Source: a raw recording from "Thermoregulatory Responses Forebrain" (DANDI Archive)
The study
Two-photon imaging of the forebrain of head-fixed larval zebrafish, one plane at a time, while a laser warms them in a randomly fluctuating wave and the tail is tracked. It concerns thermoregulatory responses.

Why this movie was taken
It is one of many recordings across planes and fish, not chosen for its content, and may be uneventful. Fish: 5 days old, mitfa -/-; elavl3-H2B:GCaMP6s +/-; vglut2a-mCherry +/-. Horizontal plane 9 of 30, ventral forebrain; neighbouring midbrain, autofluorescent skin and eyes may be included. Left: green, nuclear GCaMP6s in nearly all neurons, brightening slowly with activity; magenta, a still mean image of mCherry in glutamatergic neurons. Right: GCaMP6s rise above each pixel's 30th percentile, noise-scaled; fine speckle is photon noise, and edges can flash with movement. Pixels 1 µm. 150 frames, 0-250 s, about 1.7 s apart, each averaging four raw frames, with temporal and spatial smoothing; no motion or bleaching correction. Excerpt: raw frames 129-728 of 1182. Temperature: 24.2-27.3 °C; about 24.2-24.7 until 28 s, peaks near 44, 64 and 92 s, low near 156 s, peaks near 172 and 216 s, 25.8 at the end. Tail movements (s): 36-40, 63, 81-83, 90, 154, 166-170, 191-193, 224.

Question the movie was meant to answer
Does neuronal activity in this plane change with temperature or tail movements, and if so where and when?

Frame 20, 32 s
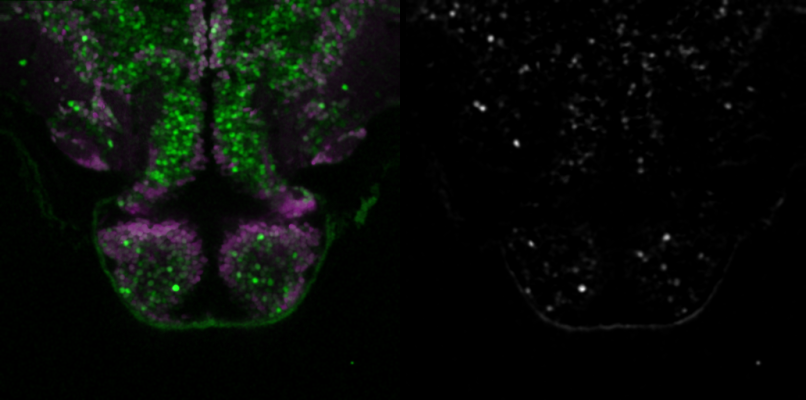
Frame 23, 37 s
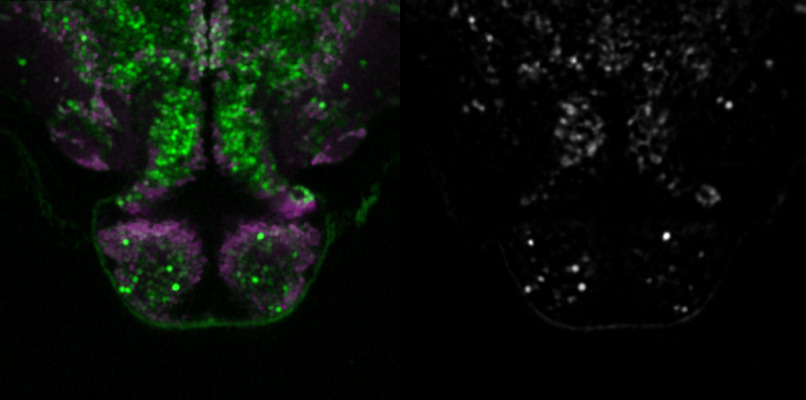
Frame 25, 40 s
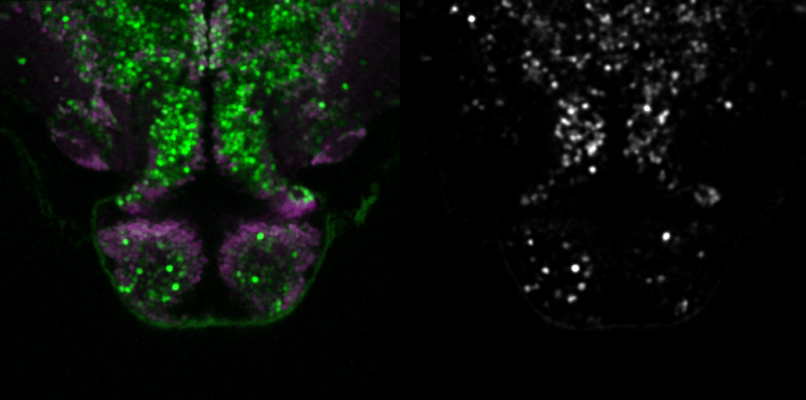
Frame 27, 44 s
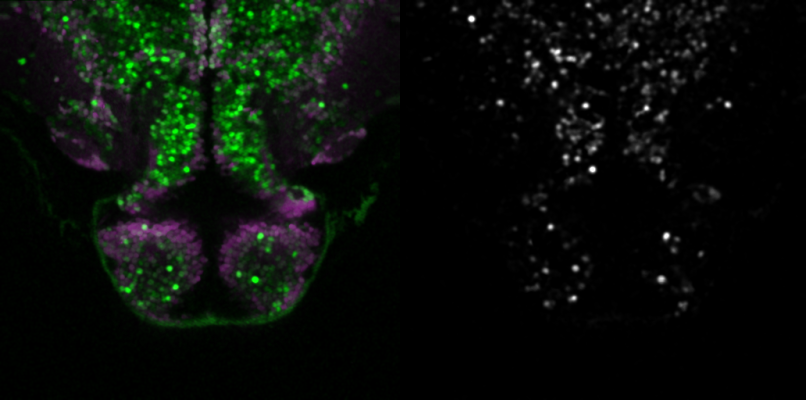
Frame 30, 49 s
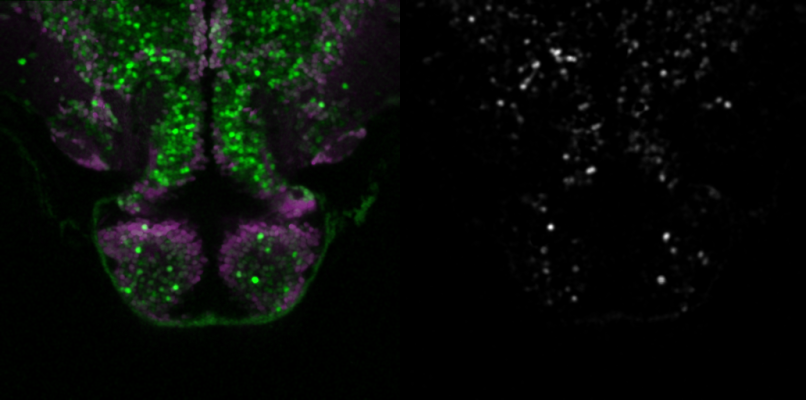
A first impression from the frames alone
Column response appears graded by tail-bout duration, which could replace the proposed warming gate. The notes explain the uneven column responses by warming gating movement. The listed bout lengths order them almost as well. The roughly 4 s bouts (36-40, 166-170 s) precede rises of about 50-70%. The 2-3 s bouts (81-83, 191-193 s) give about 20-35%. Single brief movements (63, 154, 224 s) give weak rises. The two brief movements that 'failed' during cold or cooling were also short. Nuclear calcium integrates firing over seconds, so longer swimming should give larger signals. This is a simpler rival that the notes did not test. Against it, the first surge starts before movement and both long bouts coincide with the steepest warming.

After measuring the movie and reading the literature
Longer tail movements, bigger forebrain signals, in one fish
In one warmed zebrafish larva, two probable thalamic cell columns brightened most at the two longest of eight tail movements, but those two also fell in the fastest warming, so movement length is a workable alternative to a warming gate and not yet a replacement for it.

The needed tests that could not be run come first: tail vigour, exact bout times, the full recording and other planes of this fish were not available. Cause is therefore untested. In this excerpt both long bouts coincide with the fastest warming, and duration and warming rate correlate at 0.77-0.93.

What is seen holds. Across eight movements, column brightness rises by 0.50 and 0.37 for the two 4 s bouts, 0.22 and 0.15 for the 2 s bouts and -0.02 to 0.14 for four brief ones. Six of eight exceed every no-bout rise. The ordering is a population feature: 30 of 45 spots show it on average, only 3 of 45 event by event.

Cells that surge favour duration. With cells chosen only from the 2 s bouts, duration predicts left-out blocks with R2 0.75-0.78, bouts multiplied by warming 0.64-0.66, and warming 0.27-0.46. Fitted without the long bouts, duration predicts them to within about a quarter, while bouts x warming overshoots about twofold.

Other measurements go against this. For the whole-column mean, the signal the claim names, bouts x warming does as well or slightly better than duration, and better once a bout term is added. Only 14 of 45 spots are predictable, and duration beats bouts x warming in just 9. On the short-bout data alone, bouts x warming fits better (0.83 against 0.77). In another fish, other6, warming multiplied by duration beats duration. Three equally brief movements differ: 0.63 near a warm peak, 0.07 in cold, 0.04 in cooling, which partly meets the reader's refutation condition unless the first swim was stronger.

Repeats are thin. One of five other movies shows grading (rho 0.69-0.79, 11 bouts), weaker when bouts are well separated (p=0.074, n=7) and with 5 of 11 bouts above noise. Pooled over four other fish, duration remains (p=0.002) and warming does not (p=0.34).

Averaging and smoothing flatten brief events and blur onset by 2-3 s, so they may add to the grading. Flat skin and recurring cells make gross motion unlikely, but axial movement is not excluded. The posterior region grades too, so the signal may be brain-wide.

The probable source paper, PMC10310322, already reports thalamic swim-start and vigour coding, with vigour summed over the bout, and gating neurons. What remains is a small comparison in one plane: duration is a credible simpler account of the large surges and does not replace the gate. Thalamic identity is inferred from shape.

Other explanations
1. Warming gates or scales movement responses, alone or with duration (about 33%). For: whole-column model scores above; 63 s (near a warm peak) recruits surge cells, 154 s (cold) and 224 s (cooling) do not (paired p=0.0002 and 0.001, 20 cells of one fish); other6; pooled warming p=0.046 including the main fish; on the short-bout data alone bouts x warming fits better (0.83 against 0.77). Against: it overpredicts the long bouts about twofold; other4's three 2 s bouts give 0.05-0.07 from cooling to fast warming, though these are within no-bout noise (maximum 0.146); other5's 1 s bout in cooling gives 0.25 against 0.26 and 0.22 later, but with a 1.6 px shift.
2. Warming drives both swimming and columns (about 7%). For: warming alone reached R2 0.50 in one surge-cell selection; signal creeps up at 59-60 s, before the 63 s bout; left column at 36 s fits best about 1 s early; rises without a nearby bout of 0.10 (other3, 230 s) and 0.107 (other6, 22 s). Against: 166 s surge fits about 2 s late; little or no rise at several other fast warmings.
3. Movement or focus artefact (about 5%). Against: flat skin, repeated cell pattern, decay over seconds. Column signal correlates with shift at -0.24 in main, 0.54 in other5.
Brain-wide arousal overlaps with the preferred account: the posterior region grades too (0.39, 0.34; 0.14, 0.16).

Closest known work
Nearest, opened (passages only): PMC10310322. Same: experiment type, indicator, thalamic swim-start and vigour coding, and swim/temperature gating. Differs: network encoding models over 25 fish, no duration-against-gate comparison in the passages read. Left as new: only the event-by-event ordering in this one plane and that comparison. PMC10545542 (not opened; abstract opening): mesencephalic locomotor region controls swim duration; drives swimming, not thalamic signals. PMC4841782 (not opened): exploratory swimming activity, different question.

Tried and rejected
- Could not be run: tail vigour and exact bout times, all 1182 raw frames, other planes of this fish.
- First cross-validation chose kernel delays, and cells, on the full data; replaced by nested fits with cells from 81+191. Duration fell from 0.81 to 0.75-0.78 in that selection. Cell choice still uses those two bouts.
- Processing as the cause: four-frame averaging plus 1-2-1 smoothing blurs 2-3 s and lowers brief peaks more than long ones, so it can add to the grading; the models include both, but true lengths of 0-1 s events are unknown. Assumed minimum lengths of 0.2-1.5 s give duration 0.71-0.80, tying bouts plus bouts x warming (0.71) at 0.2 s. Mean projection over columns mixes cell sets. The excerpt (600 of 1182 frames) holds only two long bouts, both in fast warming, so it could create the confound. Display contrast is fixed; saturation and bleaching rejected as main cause.
- Onset timing to decide cause: inconclusive, lags -1.2 to +3.6 s.
- Cross-validation for other3 and some other4 fits is meaningless (too few bouts). other4 rises at 235-250 s without listed bouts are unexplained.

